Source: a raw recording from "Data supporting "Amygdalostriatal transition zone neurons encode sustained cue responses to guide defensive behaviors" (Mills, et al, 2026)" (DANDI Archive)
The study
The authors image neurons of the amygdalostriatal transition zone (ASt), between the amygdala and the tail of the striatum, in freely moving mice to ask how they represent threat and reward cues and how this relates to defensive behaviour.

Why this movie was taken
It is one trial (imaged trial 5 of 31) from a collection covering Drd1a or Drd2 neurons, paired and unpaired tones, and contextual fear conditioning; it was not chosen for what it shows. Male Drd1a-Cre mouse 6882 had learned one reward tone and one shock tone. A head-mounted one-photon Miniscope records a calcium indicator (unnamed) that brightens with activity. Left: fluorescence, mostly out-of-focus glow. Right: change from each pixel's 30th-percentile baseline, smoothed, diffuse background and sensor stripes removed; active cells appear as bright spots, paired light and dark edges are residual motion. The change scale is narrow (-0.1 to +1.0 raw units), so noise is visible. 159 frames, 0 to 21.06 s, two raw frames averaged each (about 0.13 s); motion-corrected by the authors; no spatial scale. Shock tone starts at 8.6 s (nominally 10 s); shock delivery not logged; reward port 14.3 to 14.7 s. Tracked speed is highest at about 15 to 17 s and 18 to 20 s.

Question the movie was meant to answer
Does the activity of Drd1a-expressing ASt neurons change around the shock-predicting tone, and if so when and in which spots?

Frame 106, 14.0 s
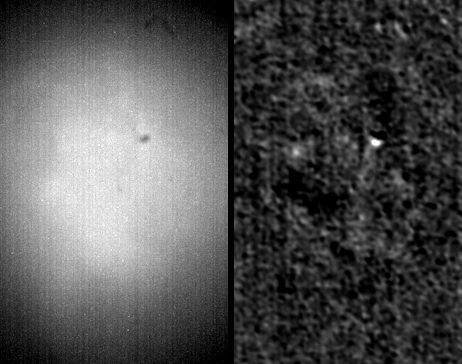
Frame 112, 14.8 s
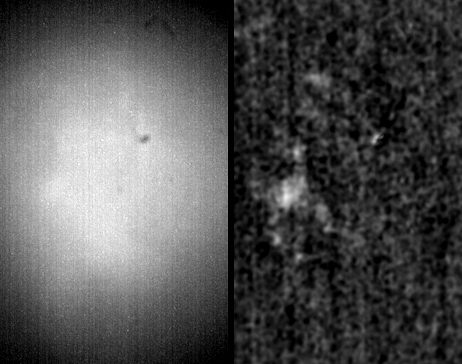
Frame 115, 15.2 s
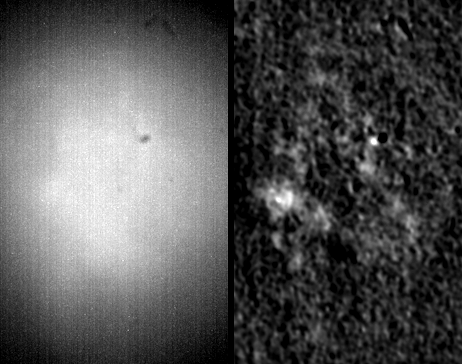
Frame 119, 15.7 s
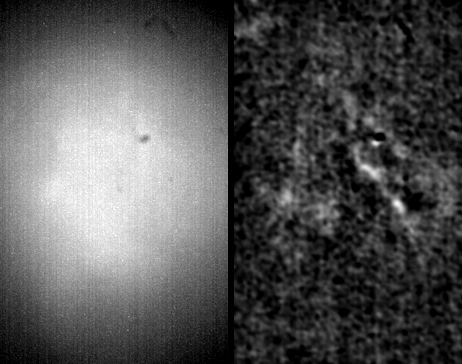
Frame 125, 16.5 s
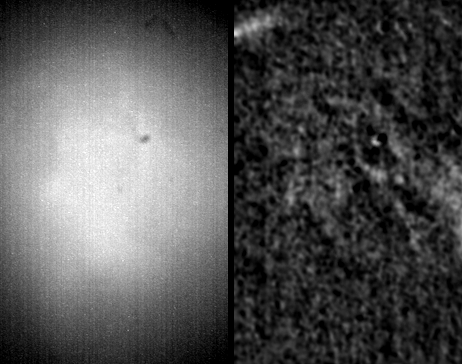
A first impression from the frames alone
Running brightens the whole field about as much as tone onset does, yet does not light the far-side territory. Seen: at 14.9 to 16.0 s total fluorescence rises by about 2%, slightly more than after tone onset (about 1.7%), but the broad far-side patch prominent at 9.6 s is absent; the change map shows the port group, a winding line and later a band at the neighbouring margin. Inference: far-side responses are not just a fixed multiplier on field brightness, nor a simple readout of speed, since the patch lights at low speed after the tone and fades during the second run. This within-trial comparison favours selectivity for salient or aversive events. Displacement is larger during the run and could mask a weak patch.

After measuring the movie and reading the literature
Tone and mid-tone run brighten neighbouring spots
In one trial of one mouse, a run during the warning tone brightened the whole view of deep-brain neurons and a strip at its margin, while the neighbouring patch that had answered the tone rose only weakly above its surroundings, so this single run does not show that the patch cares only about threat.

The question is whether Drd1a neurons of the amygdalostriatal zone that answer a shock tone also answer running. The first reader saw the field brighten in a mid-tone run without the far-side patch that had followed tone onset. The decisive tests cannot be run here: more runs of this mouse, a calcium-independent channel, and the shock time. Everything rests on one run.

Part of the observation holds. Whole-field light rises 1.95% over its immediate baseline in the run and 1.45% after tone onset; from the pre-tone level the peaks are 2.85% and 1.68%. But the far-side territory is not dark. Its raw light rises 3.12% in the run and 3.87% at the tone, largely meeting the reader's own refuter. The displayed map hides this by subtracting a local background that is itself bright. After removing the left field, 1.31% remains in the run, against 2.55% at the tone; a regression including shift and focus leaves about 40% of the tone value.

What survives is a change of place. The brightest far-side point moves about 38 pixels, to the neighbouring margin. The patch exceeds the margin in 7 of 7 tone frames and 8 of 8 tone-end frames but 1 of 9 run frames. Contrast goes from +1.78% to -0.35% and back to +1.14%, and survives re-registration. A tone-sized patch injected into the run frames is plainly recovered. Different sources therefore dominate the two events. That they are neuronal is inferred; blood volume and focus cannot be excluded.

The selectivity argument is weaker. The patch does light at low speed after the tone, so in this trial it is not simply speed. But at the tone-end event, probably the unlogged shock since it comes 10 s after tone onset, patch relative to whole field is 1.58, the same as in the run (1.60); only tone onset stands out at 2.67. Nor is 'running' established as the cause: the mouse had just left the port, the rise is only at the 82nd percentile of windows in its clip, and at most 1 of 7 comparable runs in three other mice resembles it. Both other paired shock-tone mice brighten at tone end.

The source paper already concludes from single units that cue outweighs movement and reports a Drd1a population average no different from unpaired controls. A tail-striatum study reports D1R+ subpopulations for shock, tone and movement onset (PMC9897731). This movie is a single-trial case of such mixed coding. Next: extract patch and margin across all 31 trials of this mouse, aligned to run onset, port exit and shock.

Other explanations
1. Same patch weakly active in the run, its shape altered by out-of-focus light from the marginal source (about 22%): the 0.19 weight left after fitting the margin is compatible; the moved maximum and reversed contrast are against its being the main signal.
2. Blood-volume change, optical refocusing or pressure on the lens in the run (about 15%): the winding line could be a vessel and the rise is broad (about 1-3% even in the corners). No isosbestic or GFP control exists in these movies. Against: a local margin maximum and a slow decay.
3. In-plane motion, background subtraction or the averaging and excerpting of the raw data only (about 2%): predicted motion effect ~0.1%; the difference persists in raw values and after re-registration. Subtraction does exaggerate the patch's disappearance in the displayed map.
4. Excitation-lamp fluctuation (<1%): the rise is not proportional across the lens in the run (bottom-left corner 0.9%, top-left 3.0%).
A genuine threat/salience-selective patch is a stronger reading of the main explanation; one trial cannot test it, and the proportional match of run and tone-end peaks is against its simple form.

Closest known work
Nearest: PMC9897731 (opened in passages): ventral tail striatum D1R+ miniscope imaging; subpopulations respond to footshock, tone and movement onset, with more movement-on responders during the tone. It already covers mixed cue and movement coding in D1R+ neurons of neighbouring tissue; it uses extracted cells and, in the passages read, makes no comparison of neighbouring territories. Left as new: only the side-by-side patch and margin in one ASt field, from one run. PMC13592531 (opened, source): same tissue and same general answer (cue, not motor output) in single-unit statistics; no spatial raw-field comparison found. PMC6338468 (abstract only): widespread GCaMP neuropil of striatal cholinergic interneurons has synchronous bouts; other cell type. PMC5871355 (abstract only): CNMF-E; large background fluctuations are intrinsic to microendoscopy.

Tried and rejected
In-plane motion (speck tracking, gradient regression, re-registration): too small. Display and subtraction artefact (pipeline rebuilt with injection): exaggerates the absence but does not create the spatial difference. Pair-averaging and the clip's own 30th-percentile baseline: averaging cannot move a maximum for nine frames, and event-locked raw baselines avoid the percentile. Choice of one trial of 31 is a real limit. Lamp flicker (corner test): rejected. Saturation: 0.02% of left pixels. Running as a general cause of field brightening: not supported in other mice. Selectivity judged by patch/whole ratio: run and tone-end peaks are equal, so the aversive-selectivity argument fails in that form.

